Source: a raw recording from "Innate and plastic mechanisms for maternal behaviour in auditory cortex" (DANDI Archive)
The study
The authors image calcium in excitatory or inhibitory neurons of the auditory cortex of female mice during playback of pure tones, pup distress calls or tempo-morphed calls, to ask how much cortical sensitivity to pup calls is innate and how pup experience and oxytocin shape it.

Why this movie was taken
It belongs to a series following virgin females co-housed with a mother and litter, imaged as naive baseline, 24 h before first pup retrieval, at first retrieval and 24 h after. This is mouse NV25 (C57BL/6), 24 h after. It is in vivo two-photon imaging of a calcium indicator (type not recorded) in inhibitory neurons; a cell brightens as calcium rises with firing. Prototypical calls (most common inter-syllable interval) and non-prototypical calls were played; the session label appears to list j1a and j3a (non-prototypical) and p26 (prototypical). Sound times are not stored, so brightening cannot be tied to a call. One grey panel, about 3.9 frames per s, 59 s excerpt (raw frames 605-838 of 1220), 3-frame running mean, light smoothing, fixed contrast. Not motion-corrected, so shifts of the whole field can change brightness. Scale and orientation unknown.

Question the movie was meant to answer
Do inhibitory neurons change in calcium signal during playback of the two call types, and which cells do so?

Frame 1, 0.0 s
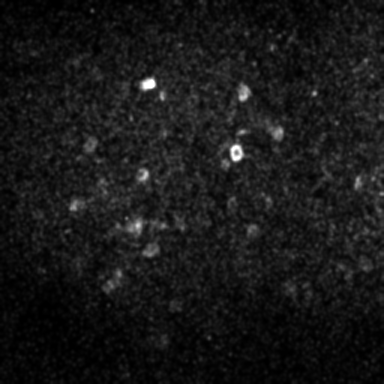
These are inhibitory interneurons in the auditory cortex of an awake-or-anaesthetised (not stated) virgin female, a day after her first pup retrieval. Such cells are a minority in mouse cortex, which fits the roughly two dozen scattered somata here, with unlabelled excitatory neurons presumably filling the dark space between them. In other work, interneurons driven by thalamic and local excitatory input release GABA that sharpens the tuning and timing of their neighbours, and pup experience with oxytocin rebalances this inhibition against excitation. Spikes open voltage-gated calcium channels, so the indicator brightens within a fraction of a second and fades more slowly. The recording asks which cells respond to prototypical and non-prototypical calls.

At this moment most somata are dim, consistent with low calcium, though brightness also depends on indicator expression and focal depth. One central neuron is a bright ring: its cytoplasm holds indicator while the nucleus largely excludes it, as does a fainter ring-shaped cell nearby. Another soma is bright throughout, which could mean strong firing, a section missing the nucleus, or indicator that has entered the nucleus, as occurs in over-expressing cells. A single frame cannot separate activity from expression; only changes from these levels can.

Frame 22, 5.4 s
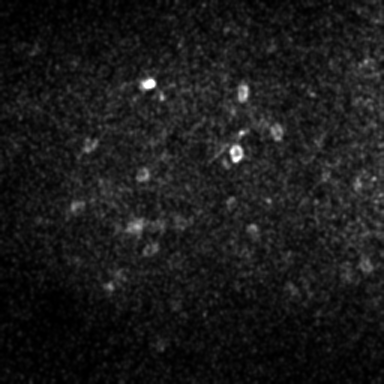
The two brightest interneurons, the central ring cell and the uniformly bright soma, carry a raised calcium level that wavers rather than bursts. Both dip at about 2.6–3.6 s, the ring by roughly a fifth, and recover by 4.6 s, while the upper neuron and most dim cells do not follow them. Interneurons that fire steadily can hold calcium up like this, with small changes in rate appearing as shallow dips, although clipping at this contrast could hide larger swings. Whether a call was played is unknown, so this could be silence, a call these cells ignore, or firing too sparse to detect here.

A thin neurite, probably a dendrite, runs beside the central cell. It is clearest at 1.5 s and again at 5.4 s, when the soma is also bright, and faint at 2.6–3.1 s, when the soma dims. A dendrite sharing its soma's calcium would do this, though a slight change of depth could too. A dim cell near the lower right edge nearly doubles in brightness at about 4.4–4.6 s and is already fading by 5.4 s, a possible small transient.

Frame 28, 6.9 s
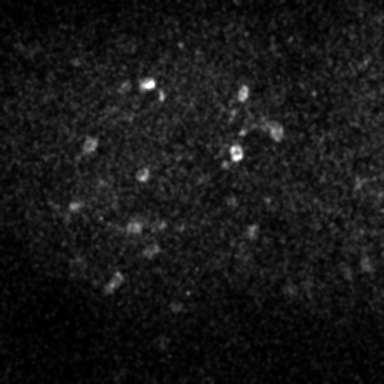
The central neuron and its neurites probably pass through a small shared calcium rise, which is ending by 6.9 s. Its thin neurite and a small spot above the ring, perhaps another of its dendrites, peak together at 5.6–6.1 s while the soma is bright. By 6.7 s the neurite is almost lost, the spot has faded by about a third and the ring has begun to dim. Calcium entering soma and dendrites together, then clearing, would look like this. The surrounding neuropil is also at its brightest near 5.6–6.1 s, so the input may be shared more widely.

The field does not shift sideways, and the upper neuron and the cell to the lower left of the central one do not fade with it, so the change is not a general loss of brightness. A slight change of depth remains possible, because other structures gain. From about 6.1 s the lower-left neuron fills out from a small spot into an elongated soma, a curved process near the right-hand neighbour becomes clearer, and a faint soma emerges beside the uniformly bright one. The lower-left neuron could be firing, but its changing outline keeps that open.

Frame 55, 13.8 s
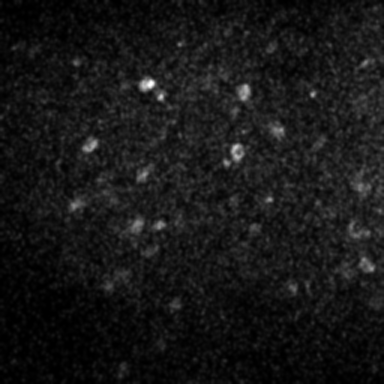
Calcium appears to fall, recover and fall again in part of this group. The uniformly bright soma, the central ring and the left-end cell of a lower row all lose about a third of their brightness between 6.1 and 7.7 s, partly recover by 9.7 s, and dip again near 12 s. The neuropil dims by about a quarter with them, while the cell to the lower left of the central neuron and several small spots do not. A shared drop in input would do this. Movement in depth is the alternative, although somata about 10 µm across change relatively little when displaced by a few microns [PMC7318612], and the field hardly shifts sideways until about 12.5 s.

Near the right edge, a ring-shaped soma rises about threefold within 0.6 s at 11.3–11.8 s and stays up around a dark nucleus, so it is a candidate for firing. The far-left neuron brightens near 9.7 and 13.3 s, a weaker candidate. The lower-left neuron dims by 7.7–8.2 s.

From about 13.1 s outlines begin to change: the curved process fades, the upper neuron's dark centre fills in, and the cell to the lower left of the central one becomes an oblique smear. The plane is probably starting to move.

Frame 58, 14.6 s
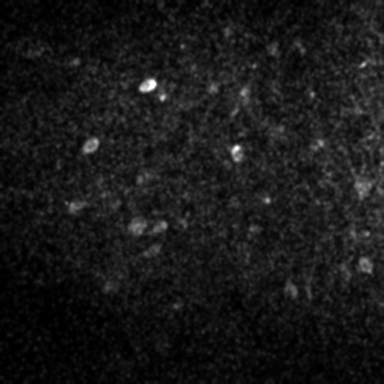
The optical plane now slips clearly to a different depth through these interneurons, without a shared calcium response. Within 0.8 s the upper neuron's broad soma shrinks to a small remnant of less than half its brightness, while a thin oblique process, possibly its dendrite, sharpens just below. The central neuron's right-hand neighbour fades almost completely, the cell to the lower left of the central one also halves, and the open ring at the right edge breaks up. Just above that ring, a triangular soma fills out, a shape that would suit a multipolar cell sectioned near its dendrite bases. Such losses beside gains, with outlines changing, fit movement better than firing.

The far-left neuron now shows a closed ring around a darker nucleus, so its earlier brightening was probably a section nearer its middle, which weakens it as a firing candidate. The central neuron narrows and its upper cap brightens as the small spot beside it fades. A somatic calcium rise should spread through the whole cytoplasm, so this lopsided gain is more likely a new section, though some firing cannot be excluded.

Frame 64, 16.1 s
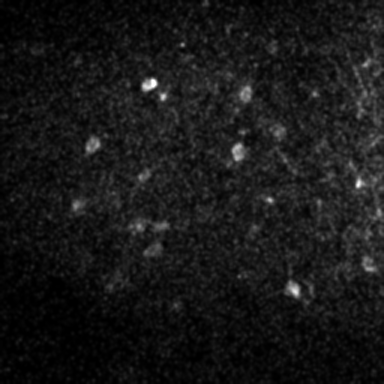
The tissue stays displaced through the focal plane and begins to return, and again no calcium rise is shared across the interneurons. The upper neuron, at its faintest near 14.6–14.8 s, regains an oval soma with a dimmer centre, and the central neuron's lopsided cap evens out into a fuller profile, which supports reading that cap as a section effect. The lower ring-shaped cell near the right edge is meanwhile reduced to a crescent.

The uniformly bright soma shows a darker nucleus inside a bright rim at about 14.6–15.4 s. Its indicator therefore does not simply fill the nucleus as in an over-expressing cell; its usual plane probably passes beside the nucleus, and clipping hides the rest. The triangular soma contracts to a compact bright spot with a thin process leading off it, probably the base of a dendrite, and fine neurites emerge nearby.

The lower-right neuron is the most interesting: its soma nearly triples in brightness over 1.5 s, to more than four times its level before the slip, and a thin process appears above it. Firing could raise calcium in both soma and dendrite, but the climb coincides with the moving plane, so it remains a candidate; a decay within an unchanged outline would favour firing.

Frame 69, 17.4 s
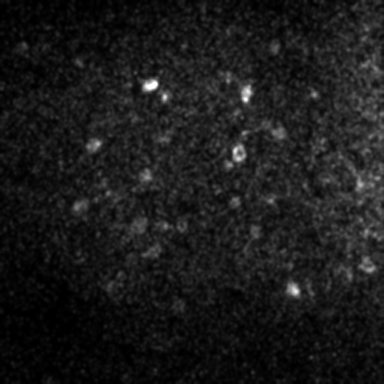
The plane is drifting back toward the middle of the central interneuron, with no calcium rise shared across the somata. By 17.2–17.4 s its filled profile opens into a bright ring around a dark nucleus. The triangular soma meanwhile dissolves from about 16.6 s into a fainter patch with a process attached, and faint somata emerge below the central cell. The curved process by the right-hand neighbour returns although the central ring is now open, whereas at 6.9 s it accompanied a shrunken ring, so the tissue probably tilts or deforms as well as moving in depth.

The upper neuron brightens steadily over the interval, most at its lower end. Firing could contribute, but its narrowing outline and uneven gain favour a new section. The lower-right neuron stays bright as its thin process fades, without the clear decay that would strengthen a firing reading.

A diffuse glow grows among the fine neurites at the right edge. Neuropil calcium could produce this, but so could a denser layer of processes entering focus.

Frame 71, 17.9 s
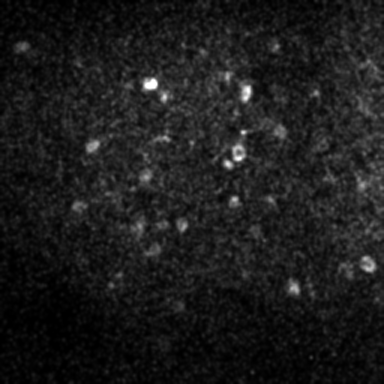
Several interneurons now brighten together within about half a second, the first shared calcium rise that movement does not easily explain. The small spot beside the central neuron, the right-end cell of the lower row, the cell below the central neuron, a small soma above the upper neuron and the neuron in the upper-left corner all gain. They reach about twice or more their level before the plane slipped. Cells that had merely lost focus, such as the right-hand neighbour, are still at or below their earlier brightness. The diffuse neuropil glow at the right edge peaks at 17.4–17.7 s and then recedes, so processes may have been firing in the same moment. The plane is still settling, so part of each gain could be focus.

The lower ring-shaped cell near the right edge closes from a crescent into a complete ring, much as it looked around 11.5–13.8 s, which is probably a section effect. The lower-right neuron dims from its peak near 16.9 s at a similar size, as clearing calcium would, though its profile is uneven.

The curved process shrinks to a bright point above the central neuron, with a faint stalk between them. It may be that neuron's own dendrite rather than its right-hand neighbour's, though overlap could mislead.

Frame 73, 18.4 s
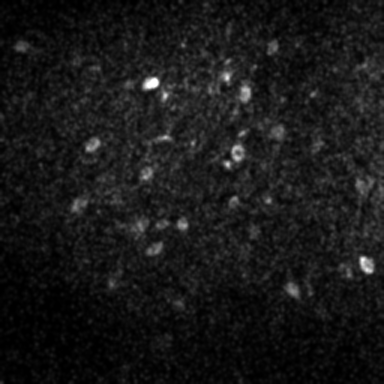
The shared activity is staggered: some interneurons are still rising as others already fade. The lower ring-shaped cell at the right edge brightens by about a third over half a second, to roughly three times its level before the plane slipped. It keeps nearly the same place and size, as a calcium rise after a burst would look. Its dark nucleus partly fills in and the gain is strongest at one upper corner, so a section moving off the nucleus could contribute; a slower fade with the outline held would favour firing. The small soma above the upper neuron climbs by about half over the same time. The small spot beside the central neuron and the cell below that neuron have already dropped by about a third or less from their peaks at 17.9 s, while the upper-left corner neuron holds its gain.

The plane is still settling. The upper neuron dims into an oval with a paler centre, and the lower-left and far-left neurons show clearer, ring-like outlines, as expected if the plane cuts nearer their nuclei.

The bright point above the central neuron lengthens into a short oblique segment while the ring stays open. This fits a neurite crossing the plane, but its parent cell remains unresolved.

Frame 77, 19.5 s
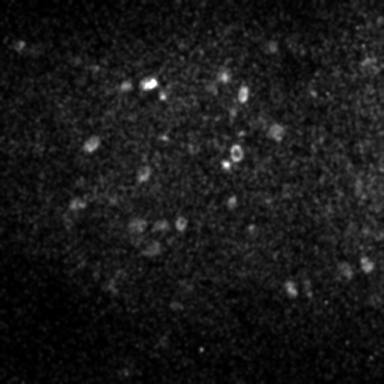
Calcium transients continue in turn through the group. The lower ring-shaped interneuron at the right edge loses half its brightness in about a second, so its rise and fall has the time course of a brief calcium transient. Its outline holds at first but looks lobed by 19.2–19.5 s, when it is dim, so a passing section could have contributed to the fade.

The soma beside the uniformly bright cell, barely visible until now, about doubles in the last half second without a similar change in that larger neighbour. The small spot beside the central neuron and the right-end cell of the lower row dip together near 18.7–18.9 s and then rise again together, which points to shared drive, since they lie several cell widths apart. The central ring stays open meanwhile, so the small spot probably belongs to a separate cell firing on its own account. The small soma above the upper neuron fades only slowly from its peak near 18.5 s.

A curved neurite left of the central neuron, probably a dendrite, collapses to a point by 18.9 s. Focus or falling dendritic calcium could explain it, because it was brightest during the shared rise.

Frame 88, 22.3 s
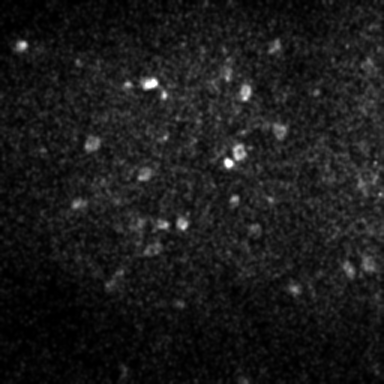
The shared activity now spreads as staggered calcium transients, while the plane is nearly still. The clearest is the soma beside the uniformly bright cell: between 19.2 and 20.2 s it rises to about four times its earlier level, then falls by half by 22.3 s in the same place. That fast rise and slower decay is what a burst should give. Its bright neighbour changes by only about a sixth.

The small round cell beside the central neuron reaches about three times its opening level by 20.2 s and stays there, so it is probably a soma firing in a sustained way; its apparent growth mostly follows its brightness, and clipping could hide further change. The right-end cell of the lower row peaks near 21 s at about five times its earlier level and fades slowly. The neuron in the upper-left corner climbs to a peak at 22.3 s. Meanwhile the upper neuron and the cell to the lower left of the central one are back at about their old levels, which argues against depth as the common cause.

In visual cortex, locomotion during visual stimulation raises activity in VIP, SST and PV interneurons [PMC5030095], and VIP cells in auditory cortex are also activated by movement [PMC6751373]. Arousal accompanying the slip could therefore be the trigger; so could a sound.

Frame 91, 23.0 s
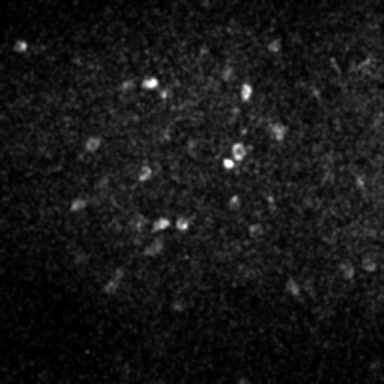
The wave of calcium moves on to another interneuron while the plane stays steady. The middle cell of the lower row, dim until about 22 s, brightens by about half in 0.7 s and lengthens slightly as its edges emerge. Firing is the likelier reason, because the field as a whole does not change. Its right-hand neighbour, the right-end cell, stays well above its earlier level but has begun to decline, and its nucleus shows again inside a ring brightest along its lower side.

The upper-left corner neuron starts to fade from its peak, and the soma beside the uniformly bright one continues its decay, so these cells entered the episode at different times and are leaving it at different times. The small round cell beside the central neuron stays bright and compact, consistent with sustained firing, although clipping could hide changes. The cell to the lower left of the central neuron shows a ring by 22.5–22.8 s without a clear change in brightness, and two thin neurites, probably dendrites, emerge near the upper right edge.

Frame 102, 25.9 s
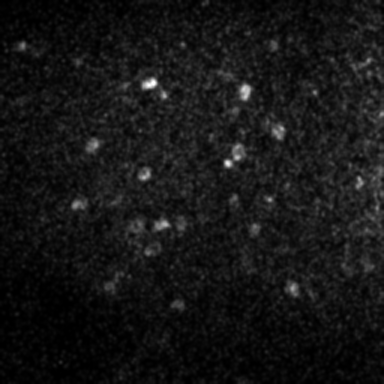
The shared episode subsides, with most of the recruited interneurons losing calcium over these three seconds. The upper-left corner neuron falls to half its peak by 24.6 s at much the same size, the soma beside the uniformly bright one returns to its starting level, and the small soma above the upper neuron fades too. The small round cell beside the central neuron drops by about a third. The right-end cell of the lower row rebounds briefly near 24.3 s and then falls to less than half by 25.9 s. The upper neuron and the cell to the lower left of the central one keep their levels, so a general loss of focus is unlikely, and clearing calcium fits better. The small cell's fall also shows that high expression alone does not explain its brightness.

The central neuron's rim dims by about a quarter and its nucleus becomes less distinct, which could be falling calcium or a slight change of section. The middle cell of the lower row stays raised. The lower-right neuron becomes a little brighter, and fine neurites and a faint glow return at the right edge near 24.6 s, so not every process is quiet.

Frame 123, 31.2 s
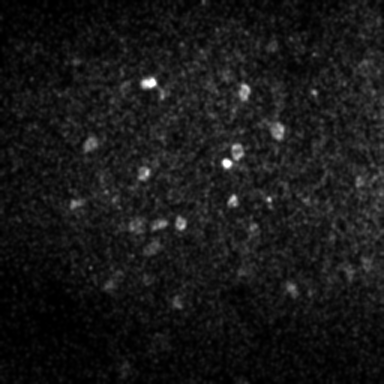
Two interneurons now rise and fall together, as cells sharing input would. The small round cell beside the central neuron and the right-end cell of the lower row brighten to about 27.5 s, fall by 29.2–29.4 s and brighten again by 31.2 s. They do so while the central ring and the cell to the lower left of it keep a nearly constant level and the field hardly moves, so rocking in depth is not needed to explain it. Shared excitation, electrical coupling or a common neuromodulatory drive are possible; none is shown here.

The cell below the central neuron joins the second rise. It is almost invisible near 29.4 s, then brightens about fourfold by 31.2 s in the same place. The middle cell of the lower row peaks at about 27 s and declines to half without rejoining, so it follows a separate course. The uniformly bright soma instead climbs to about 29–30 s, when the left-end cell of that row is also clearest, so these two may belong to a different functional set, though a slight tilt of the plane could favour them too.

The upper-left corner neuron fades to its starting level, completing the transient that peaked at 22.3 s.

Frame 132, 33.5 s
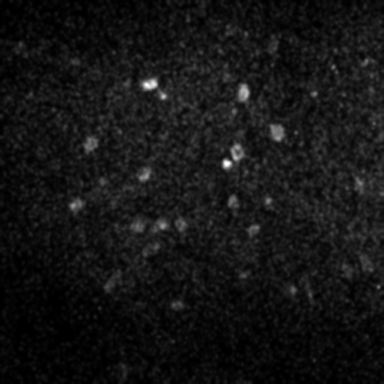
The three co-active interneurons stay high for about a second and a half and then fall together, which strengthens the case that they share input. The cell below the central neuron holds most of its gain until about 32.8 s and drops by 33.5 s in the same place, as clearing calcium would after a burst. The right-end cell of the lower row loses half its brightness over the same period, most steeply in the last second. The small round cell beside the central neuron, near the display limit until 33.3 s, is dimming by 33.5 s. The central ring keeps its level throughout, so no general fall in calcium or focus is evident.

The triangular profile of the cell below the central neuron becomes an arch and then a paler, hollow oval. A section moving toward its nucleus could add to the dimming, but some change of outline is expected as a small cell sinks toward the noise. The upper neuron recovers from a dip at 31.7 s and the central neuron's right-hand neighbour fills in, so a slight depth change may accompany these events. A thin oblique process, probably a dendrite, also appears beside the lower-right neuron as that soma fades.

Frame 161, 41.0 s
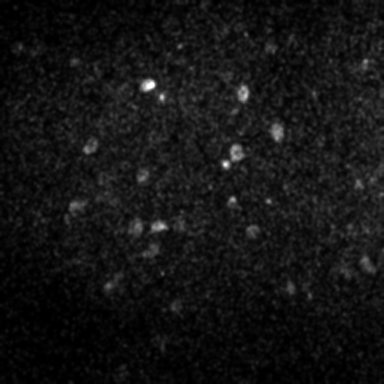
The same three interneurons keep firing in step, in several rounds of rising calcium. The cell below the central neuron, the small round cell and the right-end cell of the lower row brighten near 35 s, dim near 36.4 s, and rise again to peaks at about 38.5–39.7 s. The cell below the central neuron gives the largest of these, about two and a half times its level at 36.4 s. Its soma keeps a similar size and a darker nucleus, while the central ring changes much less. The small cell is clipped at its peaks, so its true swings are probably larger than they look. The middle cell of the lower row doubles between 34 and 39 s as well, although earlier it had followed its own course.

By 41.0 s all three have fallen, the cell below the central neuron by more than half. Some of that last step may be movement, because the cell to the lower left of the central neuron and a neuron farther left also dip briefly at 41.0 s. The earlier rounds have no such accompaniment, so shared firing explains them better than tissue rocking in depth. Whether calls, spontaneous input or arousal drive the trio cannot be told without sound times.

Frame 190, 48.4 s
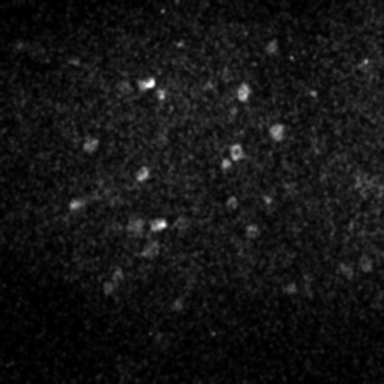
The co-active trio quietens while one neighbour stays active. The small round cell beside the central neuron flickers up near 42 s and again near 47.9 s but declines overall to less than half its earlier peaks. The cell below the central neuron settles into a faint hollow ring, and the right-end cell of the lower row falls back to its starting level. All three losing calcium together fits an end to shared input.

The middle cell of the lower row, dim at 41.7–43.3 s, climbs by about half to 45.6 s and stays raised to about 48 s at a similar size. Sustained firing would hold calcium up like this. The cell to the lower left of the central neuron and the neuron farther left merely regain their usual levels after a brief dip at 41.0 s, so their brightening needs no burst.

The uniformly bright soma loses about a third of its brightness between 42.8 and 46.6 s and looks uneven and two-lobed, while the central ring also dims by more than a quarter. These two also fell together at 6.1–7.7 s, so they may share a different input from the trio, though a shallow change of section could add the uneven look.

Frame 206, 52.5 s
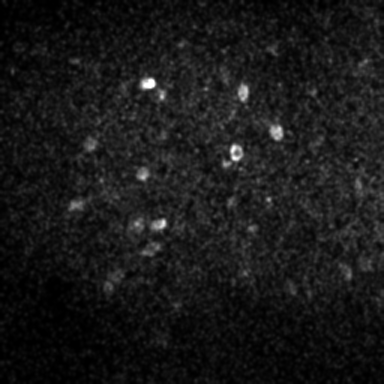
A second set of interneurons now rises together. The central ring brightens from about 51.2 s and by 52.5 s is up by more than half, its nucleus staying dark and its soma much the same size, as calcium rising through the cytoplasm should look. The uniformly bright soma climbs over the same four seconds by about 40%, and the left-end cell of the lower row starts to rise too. These are the cells that fell together at 6.1–7.7 s, so they probably share an input. The neuropil brightens slightly with them. Common movement in depth is the alternative, but during the clear slip at 14.6 s the uniformly bright soma gained while the central ring lost, and the field is steady here.

The central neuron's right-hand neighbour brightens sharply from 51.7 s, so it may join them, although its profile also changes. The middle cell of the lower row dips at 49.4 s and recovers within a second. The small round cell and the cell below the central neuron stay low, so the earlier trio does not take part. The uniformly bright cell looks compact again as it brightens, so its two-lobed look came with its dimmest phase.

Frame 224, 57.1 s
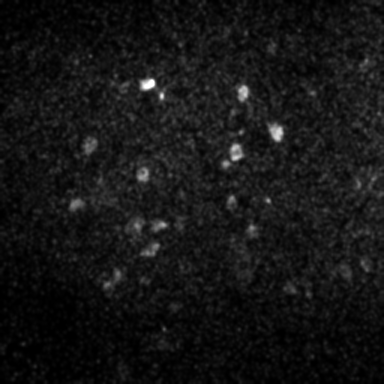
The second set of interneurons holds its raised calcium for several seconds rather than decaying, as sustained firing would. The central ring dips slightly near 53.8 s, recovers by 54.8 s and starts to fade only near 57 s. The uniformly bright soma stays high throughout, and the left-end cell of the lower row remains above its level before the rise. The central neuron's right-hand neighbour stays bright and reaches its own peak near 56.8 s, so it does not share the central cell's fade. A lasting change of section could also produce a plateau, but nothing suggests that the field as a whole moved.

Other cells follow their own courses. The cell below the lower row rises to about 55 s and declines, and the middle cell of that row drops by nearly half between 55 and 57 s. The upper neuron brightens by about half to 56.3 s, when a fine process emerges below it and a spot appears above the central neuron. The process is probably a dendrite of the upper neuron, carrying either the same calcium rise or better focus; the spot's parent remains unresolved, because earlier it brightened with the central neuron. The co-active trio stays quiet.

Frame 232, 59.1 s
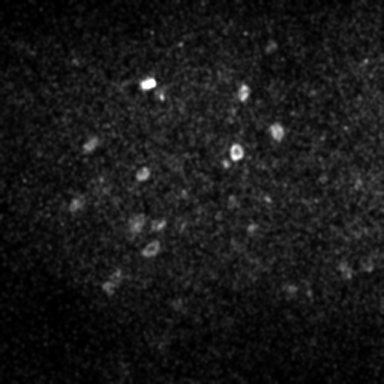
The second set of interneurons brightens once more at the end. The central ring gains about a quarter from 57.3 s and by 58.9–59.1 s is strong and even around a dark nucleus. The uniformly bright soma and the left-end cell of the lower row rise with it, and the cell below the lower row opens into a brighter oblique ring. Renewed firing from shared input would do this, though the clearer nucleus means that a small change of section could help. The right-hand neighbour meanwhile declines from its peak, so it follows a separate course. The cell to the lower left of the central neuron varies in shape with little lasting change in brightness.

The cell below the central neuron fades to a trace by 57.9 s, and the small round cell stays low, so the trio active earlier remains silent. The spot above the central neuron vanishes too, as a dendrite leaving the plane would.

The excerpt ends with the view closely resembling its opening. Groups of these interneurons have fired together at different times, but none can be called call-responsive without sound times.

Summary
Inhibitory interneurons in auditory cortex release GABA, which in other work shapes the tuning and timing of nearby excitatory cells. Their spikes let in calcium and brighten the indicator. Over 59 s the plane slipped clearly once, at about 13.5–17 s, when several somata lost half their brightness and changed outline; they recovered within about 3–5 s. Outside that episode the field stayed steady enough that most large changes are better read as calcium, although a few microns of depth change cannot be excluded.

After the slip, about nine interneurons brightened in turn, from the lower-right neuron (peak 16.9 s) to the upper-left corner neuron (22.3 s), mostly fading by 26 s. The soma beside the uniformly bright cell rose fourfold within a second near 20 s and then decayed, the clearest single transient. From then until 41 s, the small round cell, the right-end cell of the lower row and the cell below the central neuron rose and fell together. Another set, the central ring, the uniformly bright soma and the left-end cell of the lower row, was high at the start, fell together at 6.1–7.7 s and rose together again from 51 s.

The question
The movie shows that some interneurons changed in calcium and suggests which, but not that either call type caused it. Sound times are missing, so no change can be assigned to prototypical or non-prototypical calls, to spontaneous activity or to arousal. The best candidates are the co-active trio and the soma beside the uniformly bright cell. The lower-right and right-edge cells are weaker, because they rose while the plane was moving. The upper neuron and the cell to the lower left of the central one changed mainly with the slip. Cells that look flat could still have weak or sparse responses.

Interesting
1. The trio's brightness moves together although its members lie apart (correlation 0.79 and 0.68 of the small cell with the other two after 19 s). In another recording of this field the same cells co-vary for 43 s with the field nearly still. Common input, one subtype or electrical coupling could explain it. Confidence is high in the co-activity, low in its cause; subtype labelling and paired recording would test it.

2. The wave followed a movement of the tissue, and in that other recording a shift was likewise followed by brightening in many of the same cells, in a partly different order. In other work VIP cells in auditory cortex are activated by movement [PMC6751373], so arousal is a plausible trigger, but depth could contribute. Confidence is moderate; imaging with a calcium-insensitive marker, running speed and timed calls would test it.

3. The central neuron and its small round neighbour nearly touch and seem to alternate slowly, yet their fast changes are not opposed and the other recording shows no opposition, so mutual inhibition is unsupported. The uniformly bright soma shows a dark nucleus at 14.6–15.4 s, so it is not simply filled by over-expressed indicator; high steady firing or high cytoplasmic expression remain, and a z-stack with targeted recording would separate them.

